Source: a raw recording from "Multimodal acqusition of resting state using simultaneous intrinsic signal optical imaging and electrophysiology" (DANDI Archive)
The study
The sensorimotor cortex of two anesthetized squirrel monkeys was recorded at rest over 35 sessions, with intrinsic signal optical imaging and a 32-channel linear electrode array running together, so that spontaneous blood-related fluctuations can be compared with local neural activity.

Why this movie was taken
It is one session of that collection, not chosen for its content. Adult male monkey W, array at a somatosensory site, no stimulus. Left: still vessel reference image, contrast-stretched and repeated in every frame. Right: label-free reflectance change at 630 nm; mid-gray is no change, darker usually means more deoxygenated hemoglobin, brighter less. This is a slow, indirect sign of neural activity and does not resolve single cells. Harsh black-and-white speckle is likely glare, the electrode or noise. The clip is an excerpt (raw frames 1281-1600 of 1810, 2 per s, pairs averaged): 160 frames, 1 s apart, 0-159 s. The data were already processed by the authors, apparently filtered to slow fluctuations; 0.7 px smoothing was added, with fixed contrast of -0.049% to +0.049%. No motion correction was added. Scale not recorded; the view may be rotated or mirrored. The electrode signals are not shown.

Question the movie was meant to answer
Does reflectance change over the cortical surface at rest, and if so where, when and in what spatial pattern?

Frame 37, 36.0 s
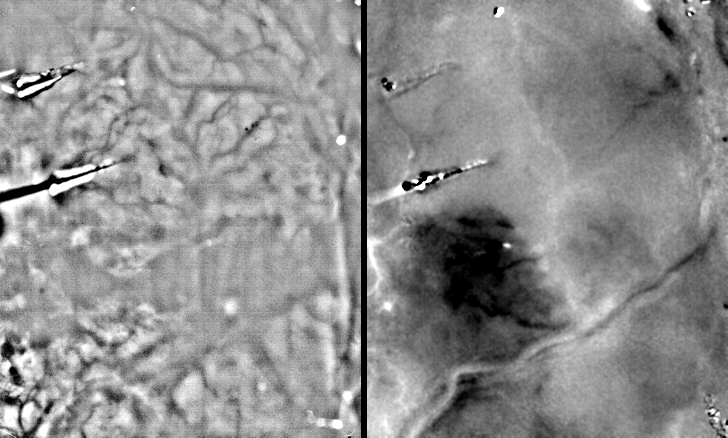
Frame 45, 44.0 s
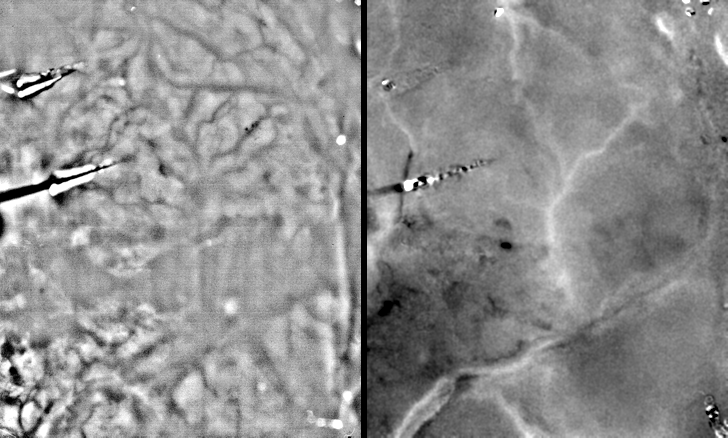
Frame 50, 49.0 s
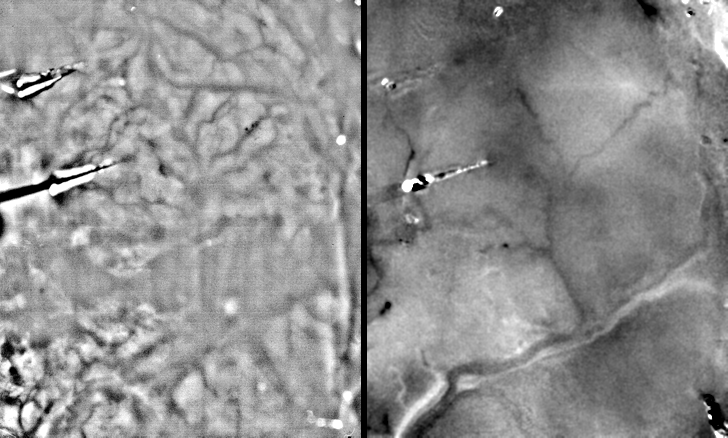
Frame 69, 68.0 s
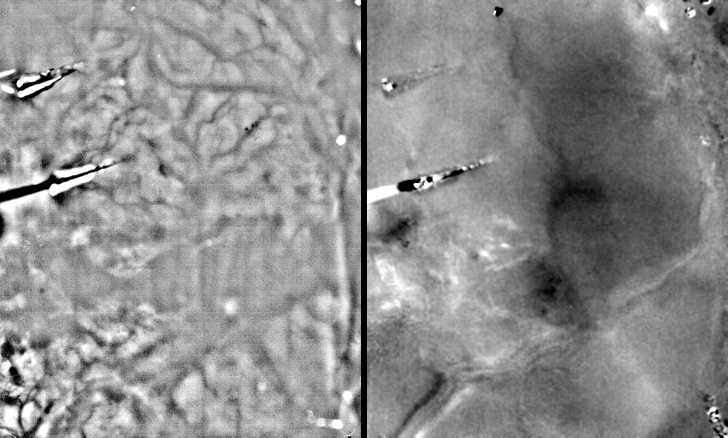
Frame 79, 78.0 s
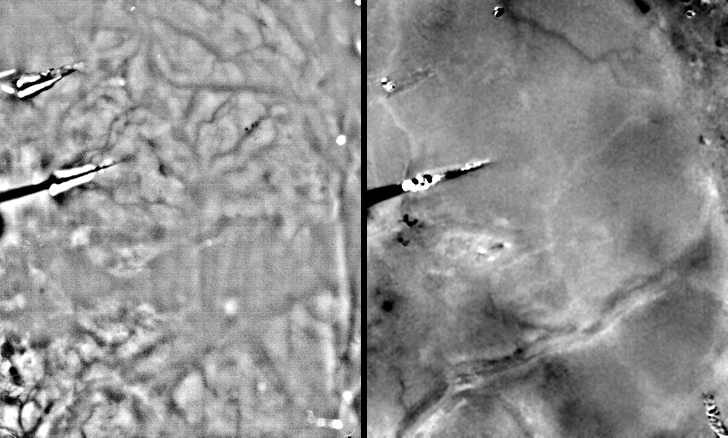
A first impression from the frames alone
The limb pairs with different branches in different episodes. At 27 s the limb brightens with the branch away from the far stem, while the far-stem branch is inconspicuous. At 104-106 s the bright route is the far-stem branch plus limb, and the other branch is nearly invisible. At 113-114 s only the other branch and upper limb are dark. At 118-122 s both branches and limb are dark, and at 145 s all are bright. At 131 s one branch is bright while the limb and part of the far-stem branch are dark. Two inputs mixing in a vein could give such switching, as could two arterial routes with separate tone. The notes treat the tree mostly as one unit, so this may explain part of the apparent reversals in direction.

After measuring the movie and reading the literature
Connected brain-surface vessel branches fluctuate partly independently
In one resting recording from an anesthetized monkey, two connected surface-vessel branches brightened and darkened partly independently, and the trunk's apparent changes of partner were no more than a constant, partial coupling would produce.

The first reader saw a vessel trunk ("limb") pairing with one branch in some episodes and the other in others. The branches do behave partly independently. The stronger idea, that the junction sums them by a stable rule, held in 1 of 3 movies and failed in the two sister movies showing the same tree.

I traced the far-stem branch (L), the other branch (R) and the limb, and subtracted neighbouring tissue. The signals are far above off-vessel lines, symmetric across the vessel and seldom clipped. Three of six listed episodes match as written; three match in part. At 27 s only the limb top brightens; at 113-114 s the whole limb is mildly dark; at 131 s the upper limb is bright while the lower is dark. L and R correlate at 0.52, so they are neither identical nor independent, and local background does not explain the difference.

Does the limb change partners? Surrogates that keep the average coupling among the three traces give as many one-branch and opposite-sign frames and as much drift in pairing (p about 0.5-0.7). Stationary, partial coupling is enough, though 160 s gives little power.

Beside the hub in the main movie, both branches help predict the limb: cross-validated R2 0.85, against 0.75 for L alone; R's addition p=0.0005. R's addition falls to almost nothing by 60-90 px at zero lag. But the top-to-bottom difference in R's weight has an interval from -0.06 to 0.62, a 6 s delay gives a borderline contribution lower down (p=0.07), and the weights differ between clip halves. Fading and fixed weights are therefore not established.

Vessel type is inferred. In the sister movies the active tree is narrower than and offset from the broad limb vein, and R's feeder crosses a broad vessel that hardly fluctuates. This favours arteries, about 65% with branch-specific tone. Venous mixing stays possible (about 15%). Flow direction, diameter and neural cause are untested.

Could processing have made it? Averaging frame pairs and 0.7 px smoothing are too small to create differences between vessels tens of pixels apart. The authors' slow filtering could alter timing and inflate chance correlations, and a 160 s excerpt holds few cycles; both limit the coupling and lag results.

The record does not mention this, and no source paper was found. Nearest opened work is branch-specific vasomotion in looped muscle arterioles (PMC6345695). What is left as new is the setting and the demonstration that apparent partner changes need no switching. This is a modest, mostly expected result.

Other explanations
1. Two venous inputs mixing in a collecting limb (about 15%). For: two-term sum fits near the hub (cv R2 0.85); the best downstream fit puts R 1 s before the limb and R led by 0-1 s; with lags free, R at 6 s gives a borderline gain in the lower limb (p=0.07), so delayed carriage of R is not excluded. Against: L follows the limb by 1 s on whole-branch traces, 0 s near hub; downstream lags did not improve the whole-limb fit; vessel position in sister movies. The fading of R is weak evidence: top-minus-bottom R correlation 0.20 (95% interval 0.00 to 0.42), R weight 0.34 (-0.06 to 0.62).
2. Background contrast (under 5%): differences survive tissue subtraction; three flank choices agree near the hub.
3. Motion or processing (about 5%): profiles are symmetric and barely clipped, but authors' filtering narrows the band and could shape apparent lags and phase relations.
4. True switching (about 5%): no excess over stationary surrogates, though power is low in 160 s.
5. Separate local neural drive under each branch: untested, electrode signals not available; compatible with the main reading.

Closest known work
PMC6345695 (opened), nearest: hamster muscle arteriolar arcades with anastomoses, different vasomotion frequencies along branching vessels, waves starting at bifurcations. Same: segment-specific rhythm in a looped network. Differs: muscle, diameter, about 0.1-0.2 Hz. Left as new: only the setting (resting primate cortex, red reflectance, slower fluctuations, peak 0.019 Hz in this short filtered clip) and the partner-change test.
PMC5215486 (opened): dilation evoked in a daughter branch conducts into the parent with little decay over 1000 um; isolated rat arterioles.
PMC7481125 (opened): evoked dilation travelling along mouse pial artery.
PMC6286957 (opened): gap junctions support evoked pial dilation in rat.
PMC8289703 (opened) and PMC5622169 (opened): slow rhythms in rat pial vessels in similar bands; the passages read do not compare branches.
PMC12285523 and PMC10423917 (opened): spontaneous hemodynamic oscillations in mouse; no branch comparison in the passages read.

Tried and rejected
Switching beyond stationary coupling: null. Lagged sums with the limb later: no gain over zero lag for the whole limb (R2 0.676; best free 0.698). Whole-branch R contribution: p=0.06. Fading of R with distance: zero-lag gain goes 0.11, 0.06, 0.02, 0.01 at 15, 40, 60, 90 px, but the bootstrap interval for the weight includes zero and a 6 s lag gives p=0.07; with the widest flank a small R gain persists at 60 px for 25-40 px gaps. Blend in sister movies: 0 of 2. In 16217862 correlation along R into the limb falls 0.96 to 0.14, but with a different path the limb still correlates 0.36-0.48 with R. Claims of a fixed blend and a coherence length were dropped.

